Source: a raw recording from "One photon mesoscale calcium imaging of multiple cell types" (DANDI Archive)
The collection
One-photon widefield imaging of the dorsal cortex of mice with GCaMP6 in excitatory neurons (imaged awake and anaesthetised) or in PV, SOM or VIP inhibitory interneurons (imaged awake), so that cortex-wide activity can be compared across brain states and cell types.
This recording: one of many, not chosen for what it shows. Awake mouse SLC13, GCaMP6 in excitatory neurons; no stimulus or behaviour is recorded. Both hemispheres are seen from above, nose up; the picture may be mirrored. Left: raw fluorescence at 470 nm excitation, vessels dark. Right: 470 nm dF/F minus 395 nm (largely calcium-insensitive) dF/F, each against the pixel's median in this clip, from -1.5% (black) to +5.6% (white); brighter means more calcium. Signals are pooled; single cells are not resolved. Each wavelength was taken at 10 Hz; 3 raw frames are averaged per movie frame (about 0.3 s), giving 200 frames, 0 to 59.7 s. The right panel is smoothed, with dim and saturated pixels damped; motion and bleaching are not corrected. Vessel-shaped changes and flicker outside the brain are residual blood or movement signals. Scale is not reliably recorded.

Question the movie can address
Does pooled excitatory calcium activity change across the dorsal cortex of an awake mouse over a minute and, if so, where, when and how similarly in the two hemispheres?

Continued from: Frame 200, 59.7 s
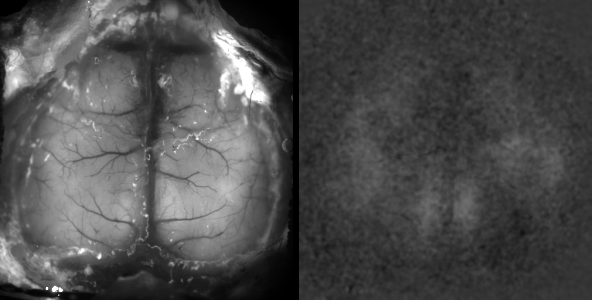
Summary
Excitatory neurons in the awake mouse's dorsal cortex share thalamic, callosal and neuromodulatory inputs. When they fire, calcium enters and GCaMP6 brightens, giving a pooled activity signal for each region. Until about 7.5 s the network fluctuated weakly, with paired mid-cortical somatosensory populations modestly raised. At 9.6 s somatosensory, retrosplenial, posterior and medial frontal populations rose together within 0.3 s. A variable active state followed until about 24 s, strongest in somatosensory and posterior cortex, with frontal cortex joining and leaving and a one-sided posterolateral burst at 17.1 s. Flicker outside the brain ran through most of 11.4–26 s, so the mouse probably moved, and blood volume rose over somatosensory cortex. In other awake mice, spontaneous locomotion likewise activates paw areas and raises blood volume (PMC10592480). Sensorimotor signal dropped at 24.6 s, and somatosensory and parietal-visual cortex were low on both sides by 29.7 s. Thereafter the network alternated between broad lows, notably at 41.7, 47.7 and 52.2 s, and partial rebounds that often began in lateral or frontal cortex. A mid-cortical volley at 53.1–53.4 s was brief, a paired anterolateral event followed at 55.5 s, and the movie ended modestly active.

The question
The movie answers it largely. Pooled calcium signal changes across the dorsal cortex: the 9.6 s onset, the 17.1 s burst, the lows at 41.7–52.2 s and the 53.1 s volley are all carried by the 470 nm signal with little change in the reference. The plateau of 10–25 s is less certain, because over somatosensory cortex the reference fell 2–6% while the 470 nm signal stayed near or below its median. Matched regions follow each other closely, with correlations over the minute of 0.95–0.98 for somatosensory, retrosplenial, posteromedial and medial frontal cortex, 0.92 for visual and 0.72–0.85 for lateral, anterolateral and posterolateral cortex; after 34 s matched pairs still reach 0.70–0.96 against about 0.5 for unmatched ones. Strength differs at times: 17.1 and 51.9 s show one-sided events. Midline strips brighten at both wavelengths and are too strong for the tiny sideways shifts measured. Elsewhere, sinus and vessel constriction during locomotion alters fluorescence in this way (PMC12119086), so retrosplenial amplitude remains uncertain. Area names are inferred from position.

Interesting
1. Several recoveries (31.2, 43.5, 48.6 and 58.8 s) began in lateral or frontal cortex, though some failed within a second, whereas 53.1 s began in the somatosensory-parietal core. Different inputs, perhaps orofacial versus body movement, could select the order. Confidence is moderate for the pattern, low for the cause. Face and body video, with onset-lag maps across many recordings, would test it.

2. One-sided posterior events at 17.1 and 51.9 s suggest that local bursts can escape bilateral coupling. Both are one-sided in the 470 nm signal itself and neither coincides with a peak of flicker, so confidence that they are calcium events is moderate, and low for their cause. Two-photon imaging or electrical recording, with whisker and eye tracking, could separate sensory input from spontaneous bursts.

3. Anterolateral or lateral cortex dipped while the core rose (9.6 and 53.4 s), which could reflect withdrawn input, local inhibition or blood signal. Confidence is moderate that the dips occur, higher at 53.4 s, where the reference is flat, and low that inhibition is the cause. Simultaneous spike recording, and PV or SOM interneuron imaging aligned to the same events, would help.

